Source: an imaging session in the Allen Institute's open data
# A motor cortex neuron that fired hardest after the reward it was meant to earn

A mouse was asked to pull a water spout towards its mouth using the activity of one neuron in its motor cortex. The first neuron given this job faced a high threshold and earned nothing. A few minutes later control passed to another cell, with an easier threshold, and the spout began to arrive. The first neuron then became the most strongly driven cell in the recording, holding a plateau of activity for nearly four seconds at each reward. Its best trigger was the event it had been asked to cause.

That neuron belongs to a small group that looks at first like a reward signal. The group responded weakly to licking at a distant spout, yet it responded in full on the one trial when the spout arrived without water. Its members also fluctuated together before any water had been earned. The session shows no learning: rewards dwindled to zero as the fluorescence signal faded beneath a fixed threshold.

## The circuit and the task

Layer 2/3 of motor cortex is a network of interconnected pyramidal neurons and inhibitory cells. It receives input from sensory cortex and thalamus and drives the deeper layers that send commands to the brainstem and spinal cord. A single-neuron brain-computer interface gives one of these cells a direct effect on the world. In published work on this task, mice raised the chosen neuron's activity about 2.2-fold within 40 trials, while most neighbours changed little (Daie and colleagues, 2026, bioRxiv preprint).

Here a three-month-old male mouse sat head-fixed in a tube. Thirty-nine cells, picked by the experimenter, were imaged about 19 times a second, 125 µm deep in primary motor cortex. The mouse carried the red calcium indicator jRGECO1a under the Thy1 promoter, which labels mainly pyramidal neurons (Dana and colleagues, 2018, PLoS One). It had also received a virus to label cholinergic axons green. The recorded colour is not stated, but the traces look like those of cell bodies and are treated as such. Activity is given as ΔF/F, the percentage rise in fluorescence above baseline.

Each trial began with a tone. Whenever the controlling neuron's fluorescence exceeded a fixed threshold, the spout advanced in steps of about 0.7 mm. Nine steps within ten seconds brought it to the mouth, and the next lick released water. The tongue could already touch the spout from the fifth step, so the mouse often licked before water was available. Licks that fell short went unrecorded.

Neuron A had control for a first block of 13 trials, lasting two and a half minutes. Neuron B had control for a second block of 132 trials, lasting 25 minutes, in which the mouse earned 20 rewards.

## Six cells switch on as the spout arrives

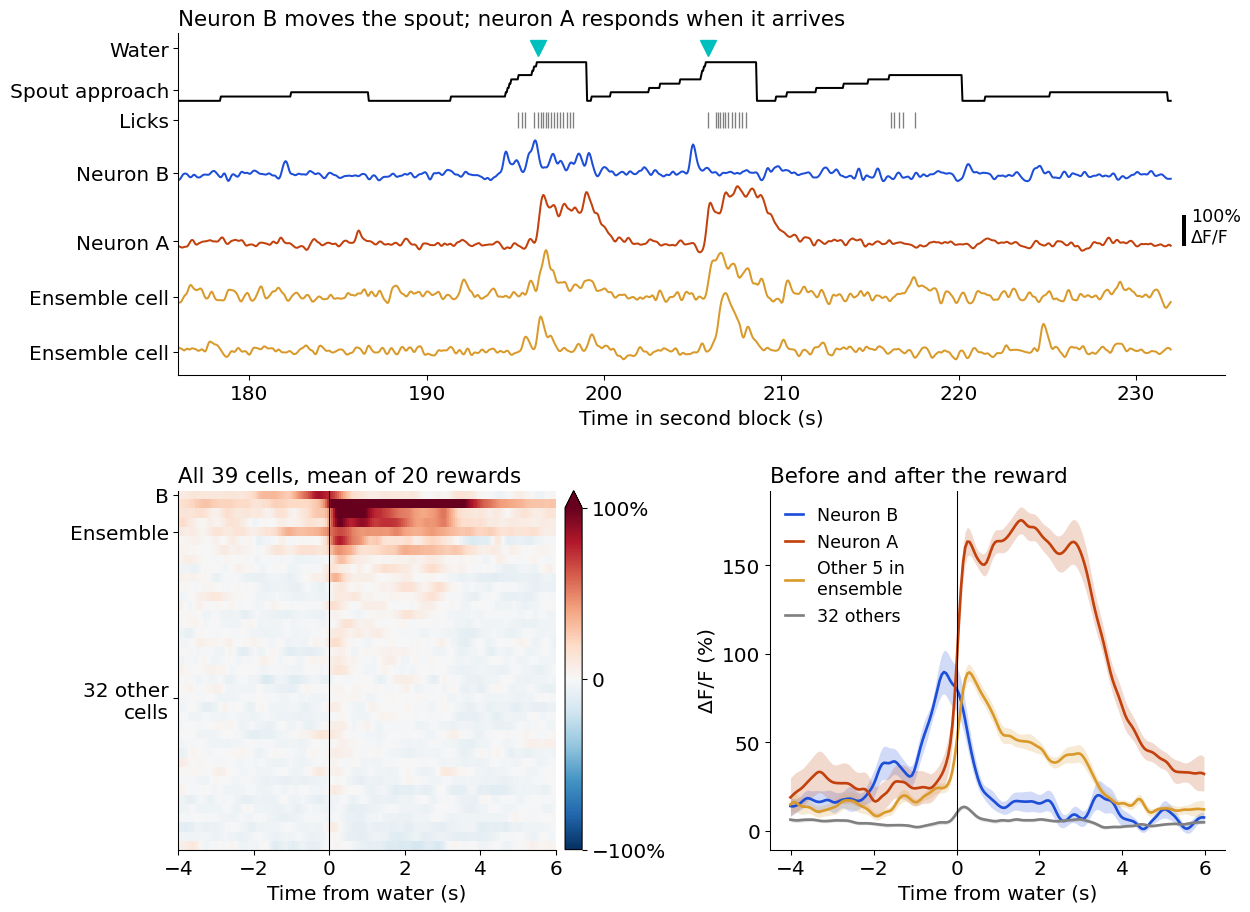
The upper panel shows two successful trials and the misses around them. Neuron B bursts, the spout advances, and a different set of cells takes over when it arrives.

Six of the 39 cells, including A, rose by an average of 27% to 149% over the 2.5 seconds after water. I call these six the ensemble. Apart from B, nine other cells changed more than chance allows, five upwards and four downwards, but all by less than 10% over that period. The 32 cells outside the ensemble and B responded mainly in a flash, averaging about 10% for the first 0.4 seconds, probably in part through light from surrounding axons and dendrites.

The six did not share one time course. Neuron A rose to about 170% and stayed high for a median of 3.7 seconds, longer when the mouse licked for longer (rank correlation 0.62). The spout itself withdrew after about 2.8 seconds. Two members gave brief responses that had halved by 0.8 and 1.3 seconds. Another began climbing more than a second before the water. Together they covered the approach, the arrival and the drinking.

The onset was abrupt and tied to the lick that released water, although on 17 of 20 rewards the mouse was already licking. In the three strongest cells its timing varied by only 0.11 seconds (standard deviation) relative to that lick. It varied by 0.17 seconds relative to the spout's arrival, and by 0.87 seconds relative to the start of the licking bout. Neuron A and one other member responded on all 20 rewards, and the other four on 10 to 16.

The onset kept its strength, but the sustained part waned. In the first second, the three strongest cells averaged 124% for the first ten rewards and 122% for the last ten. Over the next two seconds the corresponding figures were 113% and 81%. Adaptation or less eager drinking could explain the fall.

Brain movement does not explain these responses. The tissue shifted by about a micrometre during drinking, and equally large shifts at rest did not raise these three cells. Removing the glow common to the whole field also left the six responses almost unchanged. The likely cause is a sudden input that reaches the area widely but drives only a few cells strongly.

## The ensemble needs more than licking, and may not need water

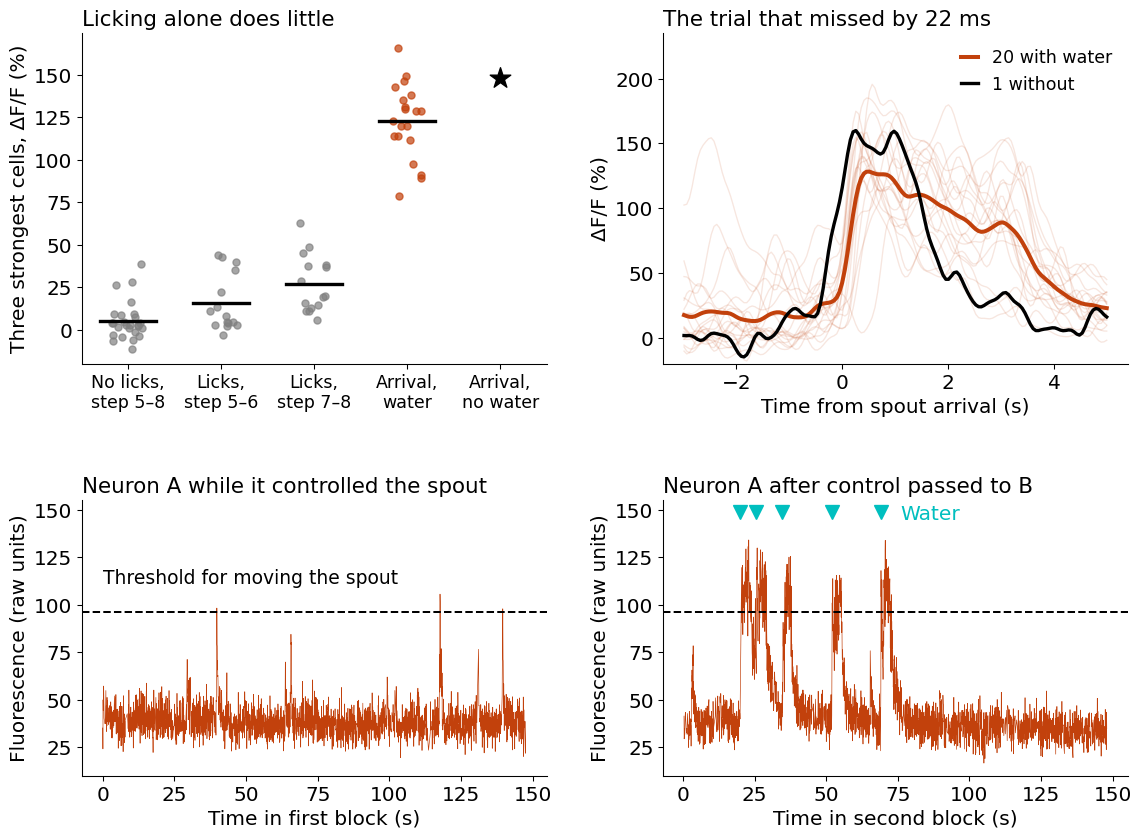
Licking, touch and water usually come together at a reward. The moving spout partly separated them, as the upper panels show. Each dot at upper left is one trial.

With the spout within reach but no licking, the three strongest cells sat at 5%, their resting level. Licking at a spout five or six steps along raised them to 16%, and licking at seven or eight steps to 27%. In the first second after water they reached 123%. The weakest rewarded response, 78%, exceeded the strongest average for these early licks, 63%.

Early licking was somewhat slower than drinking, at about 4.7 against 6 licks a second. But early licks at close to drinking speed still gave only about 35%. These cells do not simply follow the rhythm of the tongue.

One accident tested the role of water. On trial 35 the spout arrived 22 milliseconds after the deadline. The mouse licked it, but the valve stayed shut. The three cells reached 148%, within the rewarded range of 78% to 166%. Their rise began slightly before the last step, while the mouse was already licking. Neuron A's plateau lasted 2.4 seconds, shorter than usual, and the spout also withdrew earlier than usual.

This is a single trial, and leftover moisture on the spout cannot be ruled out. It does show that the ensemble can fire in full without the valve's click or a fresh drop. Once, the three cells even averaged 96% for a second with the spout out of reach, half a minute from any registered lick. My guess is that they signal firm touch around the mouth, or the change in mouth movement when reaching gives way to lapping. An expectation of water would fit too.

Other work makes a touch signal plausible. Whisker and tongue stimulation activate separate patches of frontal motor cortex, and tongue-jaw sensory cortex projects strongly to the tongue patch (Mayrhofer and colleagues, 2019, Neuron). Motor cortex pyramidal neurons also respond to water rewards, though those responses habituate as a cue-reward association is learned (Lee and colleagues, 2022, eLife). The pathway at work here was not measured.

## Neuron A's threshold demanded a reward-sized response

The lower panels of the same figure compare neuron A in the two blocks. While it controlled the spout, it gave occasional events less than a second wide. It crossed its threshold in just 4 of 2,659 frames and produced three steps in the entire block. The spout never came within reach, and no licks were registered.

Once B took over, A exceeded that same threshold on 19 of 20 rewards. Of all its frames above threshold, 96% fell in the four seconds after water, periods that made up only 5% of the block. The cell was fully capable of the required activity, but produced it almost only after the spout had arrived.

The setting is enough to explain the failure. A's threshold was about 2.5 times its baseline, whereas B's was about 1.3 times. When B's first-block activity is replayed through the control rule with a threshold as strict as A's, it too completes none of the 13 trials. With its own lenient settings B completes 11, and A, given the same settings relative to baseline, completes about 8. Such thresholds sit close to the imaging noise, and slightly stricter settings cut A's tally to one or none.

A cell driven by the outcome therefore need not make a poor controller. But a threshold set near the size of its outcome response leaves no early successes to reinforce. Thirteen trials are too few to say whether the mouse could eventually have found another way to drive A.

## Neuron B works in bursts and ignores the tone

Neuron B moved the spout in short runs. On average 5.5 of the nine steps came in the last two seconds of a completed approach. B peaked at about 90%, some 0.3 seconds before water, and had fallen to 15% one to 2.5 seconds after it, while A was still at full height. A burst, meaning a peak above 50%, came in the two seconds before 18 of the 20 rewards.

That timing is built into the task, since B's activity causes the reward. More telling is how little company it had. In the second before water B rose by 54%, two ensemble members rose by 30% and 10%, and no other cell rose reliably.

Nor did B simply follow licking. It fell back while the mouse drank, and it stayed near rest during six of eight unrewarded licking bouts. In the first block its activity tracked small shifts of the brain (correlation 0.33), so it may accompany some other movement, such as a change of posture.

The tone had no detectable effect on B or any other cell. Across 100 trial starts well clear of licking, none of the 39 cells responded reliably, and the largest mean rise was 4%. Published work on this task found many neurons modulated after the tone. Hand-picking of cells, or a mouse that made little use of the tone, could explain the difference.

B burst more often when the spout was within reach (about 10 times a minute) than when it was far (about 3). The approaching spout might excite the cell that moves it; in the published task, a pole on the spout signals its approach to the whiskers. But B's bursts come in clusters, and the first of a cluster brings the spout near, so such feedback remains a guess.

## The ensemble was coupled before the first drop

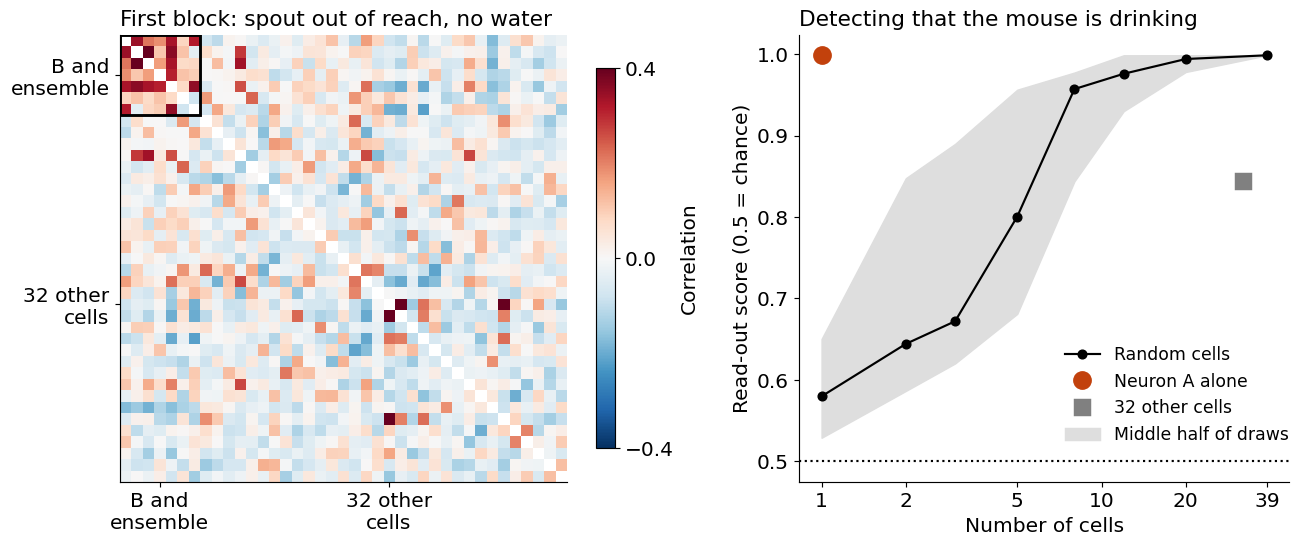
The six cells were identified by their responses in the second block. The left panel shows that they already fluctuated together in the first, when there was no water and no contact with the spout. With the field's common signal removed, their mean pairwise correlation was 0.16, against −0.01 among the 32 other cells. Fewer than one in a thousand random groups of six did as well. The difference was smaller but still present with the common signal left in (0.18 against 0.10).

The coupling persisted through 19 minutes of the second block when the spout was far away and the mouse was not licking it. There it was about 0.1, with or without allowance for brain movement. The members' frame-to-frame noise was nearly independent, so they are not one cell body counted several times.

Neuron B was loosely attached to this group. In the first block its five most correlated partners were all ensemble members. Its correlation with A, 0.34, rested on just three shared events and was 0.04 without them. The link was also weak in the quiet parts of the second block (0.06), although those periods leave out the bursts that brought the spout near.

Spontaneous and evoked activity therefore involved the same cells, but on different time scales. A's events at rest lasted about 0.7 seconds, a fifth of its plateau at the spout. Shared input or connections among the members could produce the coupling, with continued input from the mouth sustaining the plateau. Face movements or licks in the air could be that shared input. The coupling predates this session's rewards, but it may have been shaped on earlier days.

## One well-chosen cell reports drinking as well as all 39

The right panel shows how well half a second of activity distinguishes drinking from times well clear of it, tested on held-out rewards. The score is the probability of ranking a drinking moment above a non-drinking one, so 0.5 is chance.

Neuron A, the best cell in hindsight, scored 0.999 alone, as high as all 39 cells together. The median single cell scored 0.58. Eight random cells typically reached 0.95, about the number at which a sample is likely to include a strong ensemble member. The 32 cells outside the ensemble and B scored 0.84 together, well above the 0.59 that marked the upper range of shuffled timing.

The circuit thus holds a strong signal in a few cells and a faint one across many, some of it perhaps background glow. Because the cells were hand-picked, these proportions need not hold for motor cortex as a whole.

## The signal faded while the neuron kept firing

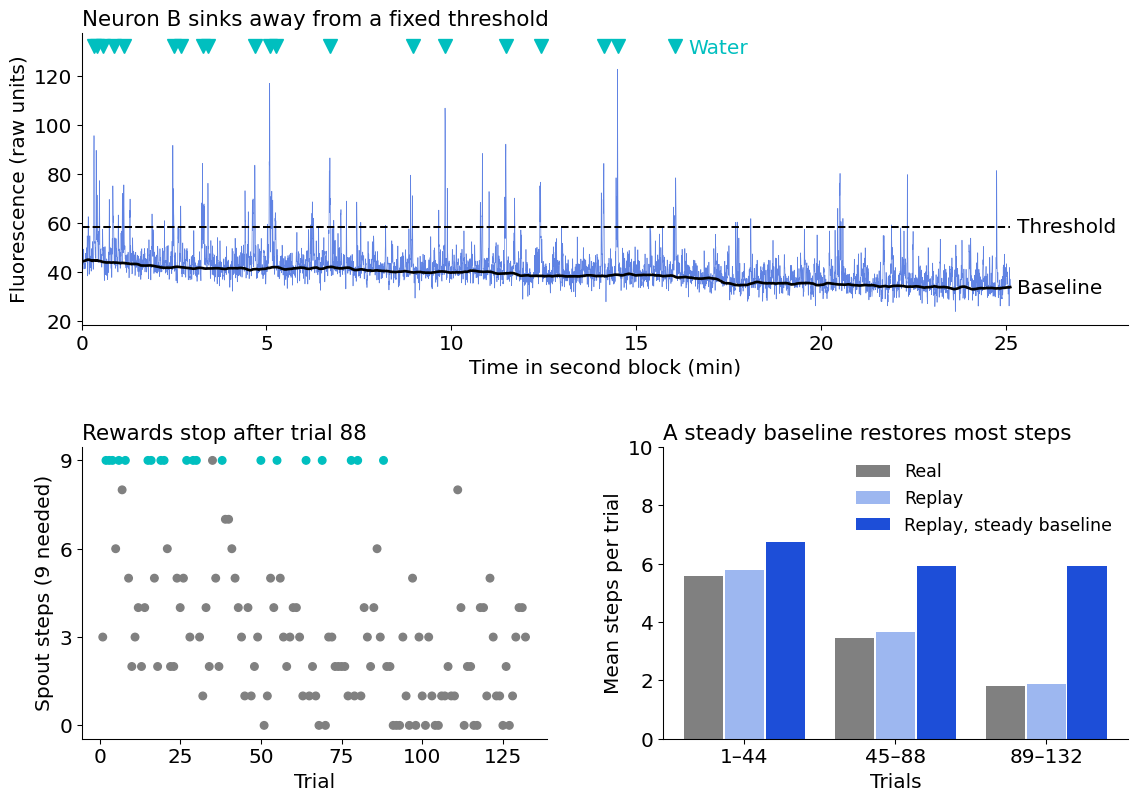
Rewards fell from 13 in the first 44 trials to 7 in the next 44 and none in the last 44. Mean spout travel fell from 5.6 to 3.5 to 1.8 steps a trial. This could be mistaken for a neuron falling silent or a mouse giving up.

B's baseline fluorescence, however, sank by 24%, from 44 to 33 units, while its threshold stayed at 58. About half of that drop also appeared in an almost dark patch of the image, including an abrupt fall near minute 17. That points to a change in detector offset or stray light. The rest was probably bleaching or another slow loss of brightness.

The drop mattered because single frames were noisier than the smoothed trace shown, with a standard deviation of about 8 units. At the starting baseline, simulated noise alone moves the spout about three steps a trial. At the final baseline it moves it 0.2 steps. Early in the block, B had roughly a third of the journey for free.

Replaying B's recorded signal through the control rule reproduces the real steps per trial (correlation 0.97) and 19 of the 20 rewards. With the baseline held at its starting level, the replay gives 6.8, 5.9 and 5.9 steps a trial across the three parts of the block. Most of the decline in travel disappears, but completed trials still fall, from 17 to 11 to 6. If the bursts are also scaled up to offset the dimming, completed trials number about 18, 15 and 12.

Drift thus explains why rewards stopped altogether, but perhaps not the whole decline. B's largest bursts, above 90%, numbered 9, 12 and 3 across the three parts. Its overall burst rate went from 4.4 to 2.9 to 2.8 a minute. Yet its bursts away from licking were no rarer at the end than at the start (2.3 against 1.8 a minute), and the mouse still licked 13 times when the spout came close on trial 111. The loss of large bursts could be either a cause or a result of the spout staying away.

B showed no sign of the usual learned increase. Its mean activity per trial, corrected for drift, had no trend (rank correlation −0.06), with only a slight rise among missed trials (0.20). It burst about as often in the first block, when it controlled nothing (4.1 a minute), as early in the second. Its existing activity, helped by noise, was enough to account for the early rewards. My guess is that the fading signal then removed the successes on which learning would have depended.

## What this session adds

In this one mouse, a few layer 2/3 cells divided up the moments around reaching a spout. One burst irregularly and could be used to bring the spout in. Six others, weakly coupled at rest, marked the arrival and the drinking with large responses. Their onset followed the lick that released water, yet they fired in full on the one arrival without it, so touch, mouth movement and expectation all remain candidate triggers. Planned omissions of water, with video of the tongue and whiskers, would help separate them.

